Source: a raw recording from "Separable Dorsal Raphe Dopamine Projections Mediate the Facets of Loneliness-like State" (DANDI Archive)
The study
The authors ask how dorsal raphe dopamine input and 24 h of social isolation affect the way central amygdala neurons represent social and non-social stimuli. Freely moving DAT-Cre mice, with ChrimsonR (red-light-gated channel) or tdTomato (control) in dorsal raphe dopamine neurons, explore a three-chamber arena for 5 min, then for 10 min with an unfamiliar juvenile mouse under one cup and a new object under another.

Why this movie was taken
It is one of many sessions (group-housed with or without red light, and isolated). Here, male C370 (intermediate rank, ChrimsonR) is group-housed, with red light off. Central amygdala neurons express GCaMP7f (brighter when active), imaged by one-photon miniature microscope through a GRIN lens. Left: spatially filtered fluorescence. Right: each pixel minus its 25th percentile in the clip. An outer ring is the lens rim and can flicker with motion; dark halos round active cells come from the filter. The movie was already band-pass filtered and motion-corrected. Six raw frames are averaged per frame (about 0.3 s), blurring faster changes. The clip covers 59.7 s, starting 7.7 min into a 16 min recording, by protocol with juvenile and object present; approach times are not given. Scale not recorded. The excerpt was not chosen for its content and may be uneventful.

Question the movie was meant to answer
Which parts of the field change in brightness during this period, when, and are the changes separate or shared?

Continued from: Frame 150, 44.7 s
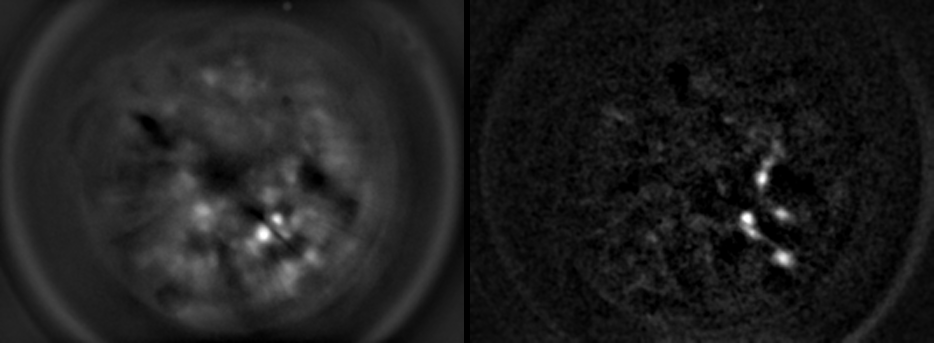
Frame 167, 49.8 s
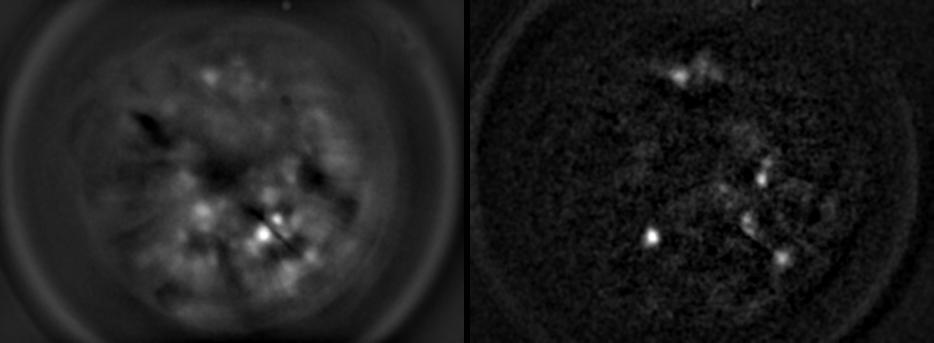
Activity shifts away from the group around the bright cluster as the neuron across the lower field begins its strongest episode. Weakly raised at about 42-46 s and not distinct at 47.4 s, it reappears by 48.0 s and is the brightest source at 48.9-49.8 s. Its compact soma and fast, lasting rise fit a burst continuing into further spikes better than displacement. It occupies the same site as the cell active around 14-20 s, so one neuron has probably fired repeatedly at different strengths.

The cluster group winds down unevenly. The far-side neuron fades from about 45 s and is weak by 48.0 s, the cluster member falls steadily through the whole interval, and the upper and low cells dim more slowly and persist. This decline began before the lower-field burst, so spikes probably tapered without needing suppression by it.

In the upper field, a diffuse patch at 48.9 s gives way to a compact core at the resting bright spot by 49.8 s, where a dark patch had been. The earlier upper neuron may be firing again, but the rim sharpens too, so persistence must decide.

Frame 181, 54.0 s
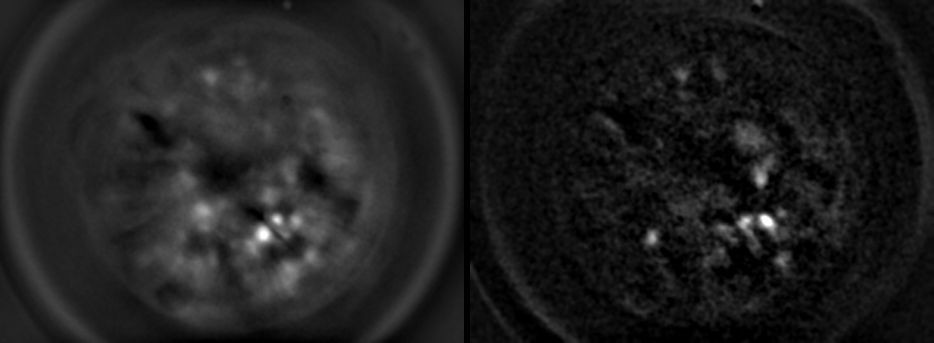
Activity returns to the bright cluster as neighbouring neurons switch on in sequence and the neuron across the lower field winds down. The far-side neuron rises first, from about 51 s to 53 s. The first neuron follows with its fourth episode: at most a faint smear at 52.2 s, it is compact and bright by 53.4 s and the strongest source at 54.0 s. The rim and streaks sharpen too, but it also stands out in the filtered fluorescence, so renewed firing fits better than displacement alone. Close onsets in adjacent cells could reflect shared input, but the same two were not active together earlier. The lower-field neuron had been dimming since about 50 s, as slowing spikes and calcium clearance would produce, so suppression by the others is not needed.

In the upper field, the compact core outlasts its diffuse neighbour and fades gradually by 52.5 s, favouring a brief firing episode. The cell above the cluster stays moderately active while the low cell fades, so their calcium levels now diverge. A diffuse patch above that active cell strengthens from about 51.5 s, perhaps neuropil or a defocused neuron. The cluster member brightens near 54.0 s along the vessel streak, so weak firing and displacement cannot be separated.

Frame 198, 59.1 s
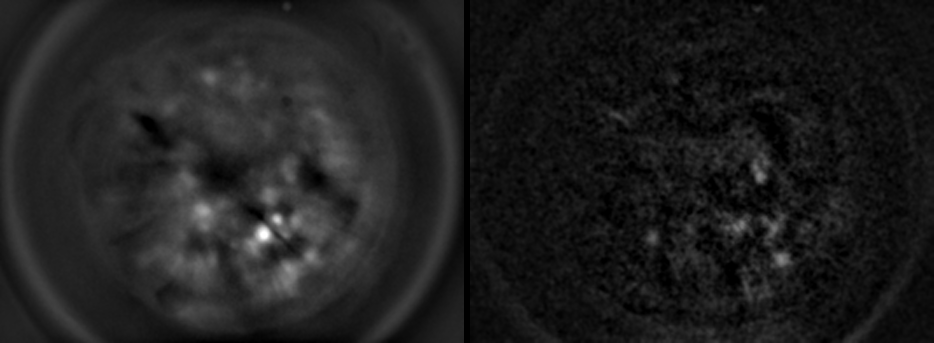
Most of the active central amygdala neurons wind down, although not at one rate. The first neuron's fourth episode stays clear at 55.8 s, when the rim is faint, confirming real firing. It halves in a little over three seconds, much as its earlier episodes did, and is a weak, diffuse remnant by 59.1 s, as slowing spikes and calcium clearance would produce. The neuron across the lower field and the upper cell above the cluster dim more gradually, and the cluster member also declines. In contrast, the low cell shows no further fall: its signal stays nearly level, at somewhat under half its 40 s peak, and is still distinct at 59.1 s. Waning common drive could explain the overlapping declines, but this cell argues against a uniform drop.

The diffuse patch above the upper cell persists at 55.8 s before fading, favouring neuropil or a defocused neuron over movement. The cluster member's tail comes and goes with the rim, so displacement contributed there. Overall, the clip supports staggered, repeated episodes with partial local overlap rather than field-wide activation; their link to juvenile or object is unknown.

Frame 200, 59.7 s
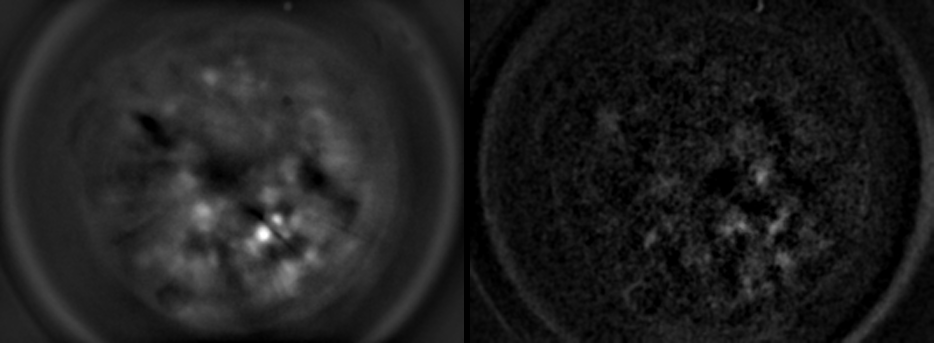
The low cell, the neuron that had outlasted the general wind-down, now seems to be fading too, so the clip ends with the central amygdala field close to its low level. Its GCaMP7f signal is compact at 59.1 s, slightly weaker at 59.4 s and diffuse by 59.7 s, as slowing spikes and calcium clearance would produce. The rim sharpens strongly at 59.7 s, however, so movement may exaggerate that last step.

The neuron above the cluster keeps a small core through the same shift, consistent with weak firing or slowly clearing calcium. The neuron across the lower field shrinks to a faint trace. No new source convincingly joins: the streak beside the vessel in the upper field spreads into a diffuse patch just as the rim changes, which favours displacement.

The low cell's later decline fits episodes of unequal length better than one synchronous shutdown, though it does not exclude a waning shared input.

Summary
Central amygdala neurons, mostly GABAergic in other work, evaluate salient stimuli and pass the result to downstream targets; GCaMP7f reports their spiking indirectly, through calcium. Here most somata rose over about one to three seconds and then faded over several, probably reflecting spike trains followed by slowing and calcium clearance. A few neurons fired repeatedly. The first neuron, beside the bright cluster, had four episodes, peaking near 2.7, 11.4, 36 and 54 s. Its far-side neighbour peaked near 21, 27, 45 and 53 s, and the upper-field neuron near 8, 25.5 and, weakly, 50 s. A neuron across the lower field was modestly active at 4-9 and 14-20 s and strongly near 50 s. One cell just above the cluster built slowly from 23 to 31 s. Three others in and around the cluster began between about 34 and 37 s, were near their maxima by about 40 s and waned unequally. By 59.7 s the field was close to its low level. Much streaking came and went with the rim and was probably movement.

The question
Largely answered for the fluorescence. Changes were concentrated in about ten recurring compact sources in the upper field, across the lower field and especially around the bright cluster. They were mostly separate in timing: averaged over cell pairs, their rises coincided no more than randomly shifted traces do, whereas the same measure found coincident rises in two other unstimulated group-housed males. At 11.4 s two distant cells are bright though their onsets differed by about three seconds. Partial sharing occurs: the upper cell and one nearer the opposite margin rise together near 6-8 s, and at 40.2 s three neighbours peak together, the best case. No neuronal field-wide rise is convincing: broad patches and streaks at 27.6 and 42.9 s accompany rim shifts. Movement, blurred timing and defocused light limit this. Links to juvenile, object or dopamine cannot be judged.

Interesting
1. The first neuron's four episodes differed in size but each lost half its signal in about 3.3-3.6 s, while the upper neuron took about 5 s in its two large ones and the low cell about 12 s. Each cell may have its own calcium clearance or its own way of tapering its firing. I am confident of the repeats at one site, less of the cause. Voltage imaging or slice recordings of evoked trains could separate these.

2. Three neighbours around the cluster began within about two seconds of one another (34-37 s), peaked together near 40 s but faded unequally. They may share an input yet differ in excitability, inhibition or clearance. Their rises correlate above chance, but the group was picked after seeing it, so confidence is low. Demixed traces over the whole session, tested for distance-dependent correlation, would help; slice recordings could look for common input.

3. The brightest resting soma showed no clear compact episode, only a slow, slight swell near 24 s and arcs around it that accompanied movement. High indicator expression, poor health or steady firing, which baseline subtraction would hide, could explain this. Absence of a clear event is moderately certain; the cause is open. Longer recordings and post-mortem histology for nuclear filling could separate these.

